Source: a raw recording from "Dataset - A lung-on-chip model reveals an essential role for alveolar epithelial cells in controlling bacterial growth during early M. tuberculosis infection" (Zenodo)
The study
The authors infect a lung-on-chip model containing alveolar epithelial cells with M. tuberculosis and measure fluorescence intensity over time in image stacks to follow the bacteria. Strain, treatment, host species, infected cell type and time since infection are not recorded for this file.

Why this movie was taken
It is one of eight small crops from two fields, in a collection made to measure bacterial growth rates; it was not chosen for what it shows. Left: transmitted light, one z-plane (14 of 14 in frames 1-3, 12 in frames 4-8). Right: maximum projection of 14 planes 5 µm apart; green is inferred to be fluorescent bacteria (single rods unresolved, halo is out-of-focus light), magenta is a second channel of unknown label. Scale 0.216 µm per displayed pixel. Eight frames, inferred 4.5 h apart: frames 1-3 span 9 h, then a gap of unknown length, then frames 4-8 span 18 h. Focus, position and brightness can jump between frames 3 and 4, and in frames 1-3 the green object lies at the end of the stack, so may look too dim or blurred. Background was subtracted per plane; contrast is fixed over time; green gamma 0.75.

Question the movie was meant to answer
Does the amount or extent of bacterial fluorescence at this site change over time, and if so how?

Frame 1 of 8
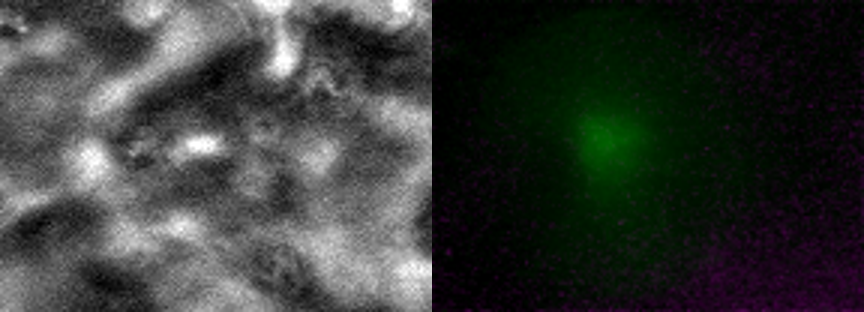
Mycobacterium tuberculosis appears to be held here mainly as one compact focus within a crowded layer of host cells. Its core of bacterial fluorescence, roughly 14 µm across, fades into a broad halo; the only other signal is a very faint trace about 40 µm away, at the limit of the field. The core is several times longer than one rod (typically 2-4 µm), so it probably represents a clump, a cord or a packed host cell, but defocus at the end of the stack widens and dims it, and bacterial number cannot be read from it.

The lung-on-chip recreates the alveolar surface, where epithelial cells form the barrier and secrete surfactant. In other work, inhaled bacteria are mostly taken up by macrophages, where they can block phagosome maturation and replicate, while epithelial cells can also be infected; in murine chips the bacteria grow as tightly packed cords in both cell types, and faster when surfactant is deficient (PMC10642369). Transmitted light shows closely packed, uneven cellular material around the focus, but borders are too indistinct to identify the host cell or tell whether the bacteria are inside it. Small arched bodies on a regular grid about 40 µm apart are probably pores of the chip membrane, not cell parts. The second channel gives only diffuse signal toward one corner and marks no cell.

The experiment asks whether this population expands. In mouse macrophages the median doubling time was about 28 h, but extracellular bacteria doubled in about 13 h (PMC9600446), so 9 h would normally allow less than one doubling; growth should appear as a gradual gain in fluorescence, whereas killing or reporter loss could lower it.

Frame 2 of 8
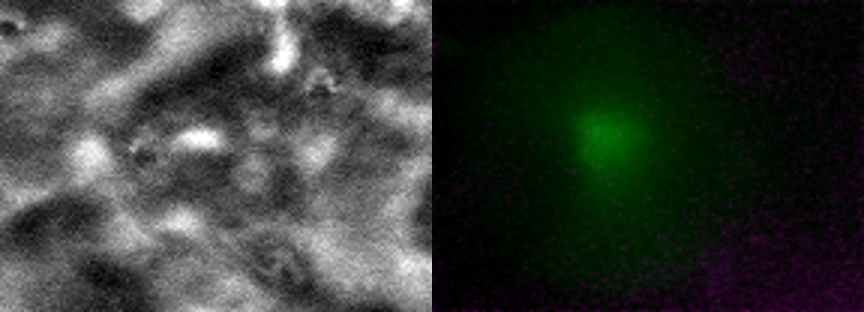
The bacterial focus stays where it was and brightens by about a fifth over these 4.5 h, without spreading or seeding a new focus. Core and halo gain in proportion while the core keeps the same width, so M. tuberculosis remains confined to one clump or one host cell. One-day doubling would add about 14% in 4.5 h, so replication could account for most of this step and somewhat faster replication for all of it. More reporter per bacterium, or a small focus shift at the end of the stack, could also contribute; one interval cannot separate these.

The surrounding host cells keep their arrangement, and the main transmitted-light landmarks persist, all shifted together by about a micrometre. A bright refractile body overlapping the focus becomes slightly more arched, and nearby granular texture changes a little, which may be cytoplasmic movement or focus. No host cell visibly rounds up, detaches or arrives, so nothing here suggests that the bacteria have killed their host or been carried off by it.

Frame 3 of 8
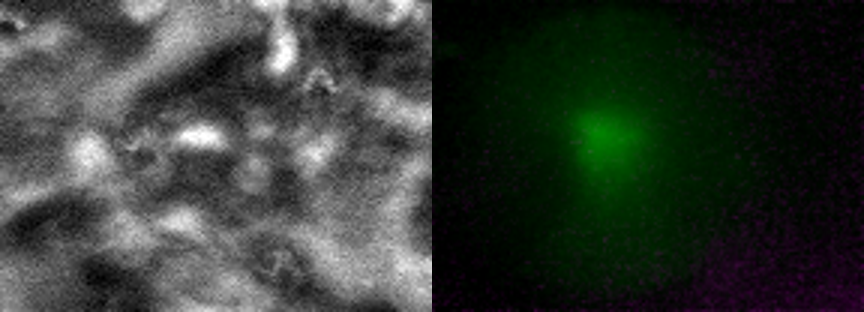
The bacterial focus brightens for a second interval while staying in place, so its signal has now risen steadily over 9 h, by about a fifth per step, as expected if *M. tuberculosis* is replicating inside a fixed clump or host cell. Core and halo gain in nearly the same proportion and the core keeps its width. Better focus would draw light into the core and sharpen its margin, and neither is clear; the membrane pores beside the focus are also about as blurred as before. That makes more emitted light likelier than refocusing, although the clump still lies at the end of the stack. The step is larger than the 14% that one-day doubling would add, so the bacteria may be dividing faster than that or each may carry more reporter, and two intervals are too few for a growth rate.

The host layer stays in place, with the refractile bodies around the focus keeping their positions and the one overlapping it keeping its size. Only the fine granular patches rearrange, probably through small cytoplasmic movements or focus changes. No nearby cell visibly detaches or breaks down as the bacterial signal rises.

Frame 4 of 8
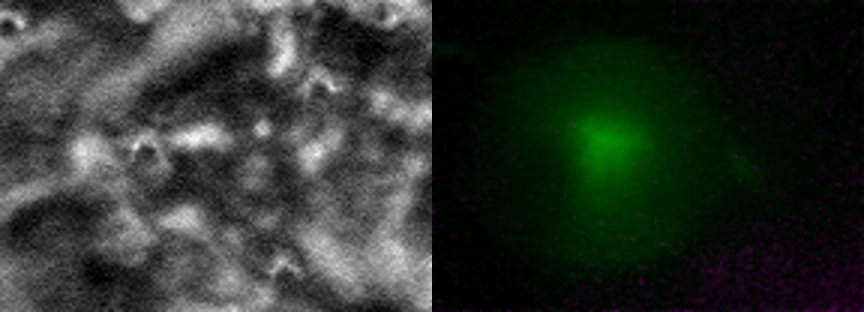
The *M. tuberculosis* population is still held in one main focus after the unrecorded gap, and the same host landmarks surround it, so neither the bacteria nor the cell layer was visibly displaced or destroyed in between. The bacterial core is about a tenth brighter at its peak and about as wide, while its halo shrinks from roughly 56 to 48 µm. A stack that now reaches past the clump would give that tighter halo, so growth during the gap is possible but cannot be separated from the change in focus.

A faint but distinct streak of bacterial signal now lies about 30 µm from the core, elongated like a small cord or a short chain of rods. It probably marks bacteria outside the main clump that were previously too blurred to detect, since only a trace was present there before; spread from the focus is a guess, because no bacteria are seen travelling between them.

The small curved bodies in the host layer look much sharper in place. Their regular spacing of about 40 µm identifies them as probable pores of the chip membrane, so their change reports refocusing and not host-cell damage. Frame 4 is best treated as a new baseline.

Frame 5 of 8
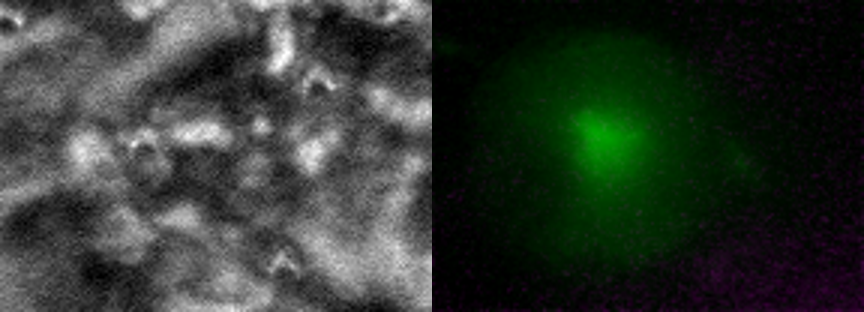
The *M. tuberculosis* focus gains roughly a quarter at its peak and nearly a third in total over this 4.5 h without moving through the host layer. Replication within a fixed clump or host cell would produce such a rise, but one-day doubling would add only about 14%, so growth must be faster than that or something else must add to it. The core brightens most along its upper margin and keeps roughly its width; most of its tiny displacement is shared by the host landmarks. The halo brightens but does not become wider, so the light comes from a stronger source and shows no bacteria spreading outward. Better focus is unlikely to explain the gain, because the membrane pores are, if anything, slightly less sharp than before. More reporter per bacterium remains possible.

The streak beside the main focus persists in the same place and brightens by about a quarter, so it is probably a small separate group of bacteria that is growing too, although its signal is weak.

The surrounding host structures persist, with slight changes in texture around the refractile body and a faint lightening just above it. There is no visible sign of host-cell lysis or of an arriving phagocyte.

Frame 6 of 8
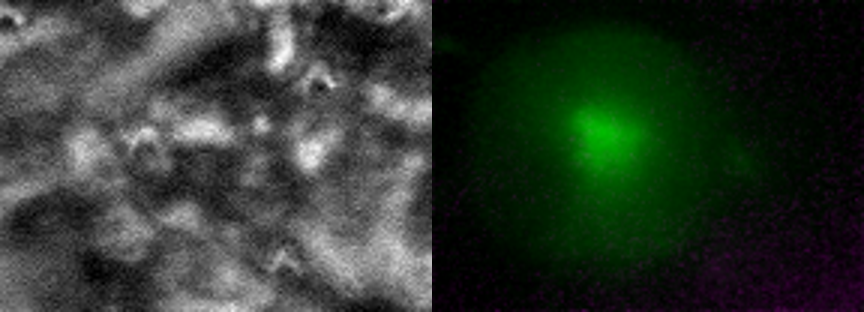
The *M. tuberculosis* focus keeps gaining signal while staying in place, the second consecutive rise since the new baseline, which fits continued replication inside a fixed clump or host cell. Its peak brightens by about a fifth and its total signal by about a quarter, again more than the 14% expected from one-day doubling, while the core keeps its lobed outline and widens at most slightly. The halo brightens in step. The membrane pores are slightly softer than before, so focus has not improved and a real increase in emitted light is now more likely, whether from more bacteria or more reporter in each.

The separate streak persists but looks more diffuse and gains nothing in this interval, probably because of the same slight defocus. A second small trace about 40 µm from the core, present since the start, brightens by about a fifth and is likely another small group of bacteria, so the gain is not confined to the main focus.

The refractile material overlapping the focus begins to extend upward over ground that was dark before. The host layer otherwise remains intact; the arched body that loses definition is probably a pore going slightly out of focus, and no neighbouring cell visibly rounds up or lyses.

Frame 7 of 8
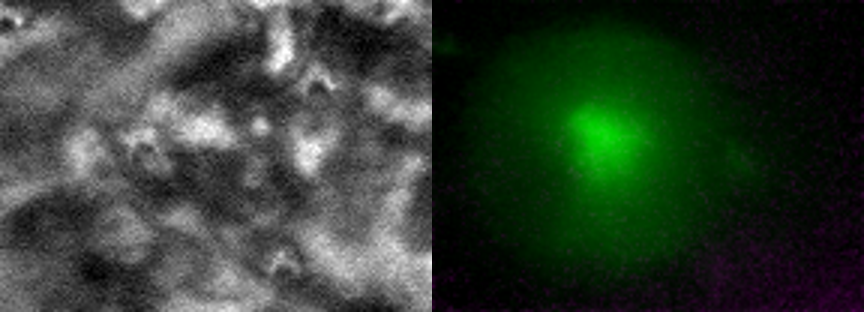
The *M. tuberculosis* focus brightens for a third consecutive interval since the new baseline, so its population is probably still replicating in place, and the mass itself now seems to be enlarging. The peak gains about a quarter and the total signal about a third, more than twice what one-day doubling would add, and the halo rises by the same third. The membrane pores are no sharper than before, which favours more emitted light over refocusing. More reporter per bacterium would look the same.

The core's area at half height grows by about 14%, and all its lobes brighten together. At the same time the refractile material overlapping it expands by roughly a third, spreading over the upper side of the focus into a broad, slanted patch. Bacterial bulk, or a host cell swelling around it, would produce both changes together, though which of the two scatters the light is not shown. The neighbouring streak and the second small trace stay in place and also brighten by about 30 to 40%, so separate small groups of bacteria probably grow alongside the main one, with no sign of movement between them.

The rest of the host layer remains intact, with no visible lysis.

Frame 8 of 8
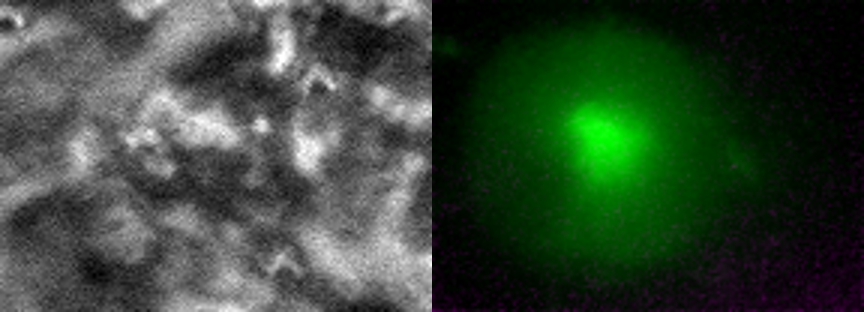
The *M. tuberculosis* population most likely ends the series still expanding in place: its signal rises for a fourth consecutive interval since the new baseline. The peak gains about a quarter, just reaching the display limit, and the total about 36%, nearly the same as the step before. The streak and the membrane pores are a little crisper, so focus may add slightly to this step. Over the whole 18 h it cannot explain the rise, because the pores are no sharper than at the new baseline.

The core keeps its lobed outline but widens again, its area at half height having grown by about half since frame 4. The refractile material over its upper side also spreads again, to more than twice its earlier area, the strongest change in the local host layer. Bacteria packing outward as a clump or cord is the simplest reading; a host cell remodelling around them is the alternative. The streak has roughly doubled in signal over the 18 h and the second small trace has tripled, both in place, without visible lysis or an arriving phagocyte.

Over these 18 h, total fluorescence at the site triples and its peak rises 2.3-fold. If brightness tracked bacterial number, that would mean doubling in about 11 to 15 h, near the 13 h reported for extracellular bacteria and faster than the 28 h median in mouse macrophages (PMC9600446). Sustained growth is the likeliest cause, but rising reporter per bacterium could inflate that rate.

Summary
*M. tuberculosis* can replicate within a clump, a cord or a host cell, so an expanding population may raise local fluorescence without travelling. Here, one bacterial focus about 14 µm across stays fixed among host structures. Its signal rises by about a fifth per 4.5 h in frames 1-3, although its position at the end of the stack limits that reading. After a gap of unknown length, it brightens at every interval over a further 18 h (frames 4-8), by 27-36% in total signal per step. The core keeps its lobed outline but widens, mostly in the last two intervals, while the halo, mostly out-of-focus light, brightens with it. Two faint satellites, a streak about 30 µm away and a trace about 40 µm away, stay in place and brighten too.

Refractile material overlapping the focus more than doubles in area between frames 4 and 8. The rest of the host layer shows no visible lysis, detachment or phagocyte arrival; the small arched bodies, on a 40 µm grid, are probably membrane pores. Continued bacterial accumulation in place is the likeliest account, but whether the bacteria are intracellular, and in which cell type, remains unknown.

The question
Largely answered for fluorescence. Total signal at the site rises about 1.4-fold over frames 1-3 and 3.1-fold over frames 4-8, where the peak rises 2.3-fold. The extent also grows: above its halo, the core's area at half height goes from about 105 to 157 µm² in frames 4-8, after no clear change in frames 1-3. Nothing moves away from the focus, and no net loss of signal appears within either run.

Focus does not explain the rise in frames 4-8, since the membrane pores end no sharper than they began. If brightness tracked bacterial number and the steps are 4.5 h, doubling would take about 11-15 h. That is faster than the 28 h median in mouse macrophages and near the 13 h of extracellular bacteria (PMC9600446), although intracellular populations doubling in under 10 h are reported (PMC13522540). It is an apparent rate only, because projected brightness also depends on reporter per bacterium. The frame 3-4 step cannot be used.

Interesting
1. The rise is faster than one-day doubling in every interval of frames 4-8. Three other sites in the deposit rise 1.9- to 2.7-fold in total signal over the same frames, and all four sites have their largest steps in the last two intervals. Their different rates favour local growth, while the shared timing hints at a common influence, such as reporter expression, culture conditions or illumination. Confidence is moderate. Depth-integrated intensity with genome counts or a constitutive second reporter would test this.

2. The satellites differ: the trace at 40 µm triples in 18 h, like the main focus, while the streak only about doubles. The streak may be a slower-growing group in a different niche, but it is faint, close to the bright halo and sensitive to focus. That both persist and brighten is fairly secure; the difference in rate is not. High-resolution stacks with a replication reporter, plus host-membrane and macrophage markers, would distinguish these.

3. The refractile material spreads over the focus as the core widens. At another site in the same field, refractile bands trace the bacterial signal closely, so the material may be a growing bacterial mass, perhaps a cord like those described in lung chips (PMC10642369). A host cell remodelling around its load is the alternative. Confidence is moderate that the change is real and low for its identity. Membrane, lipid-droplet and viability dyes, with electron microscopy of the site, would test this.

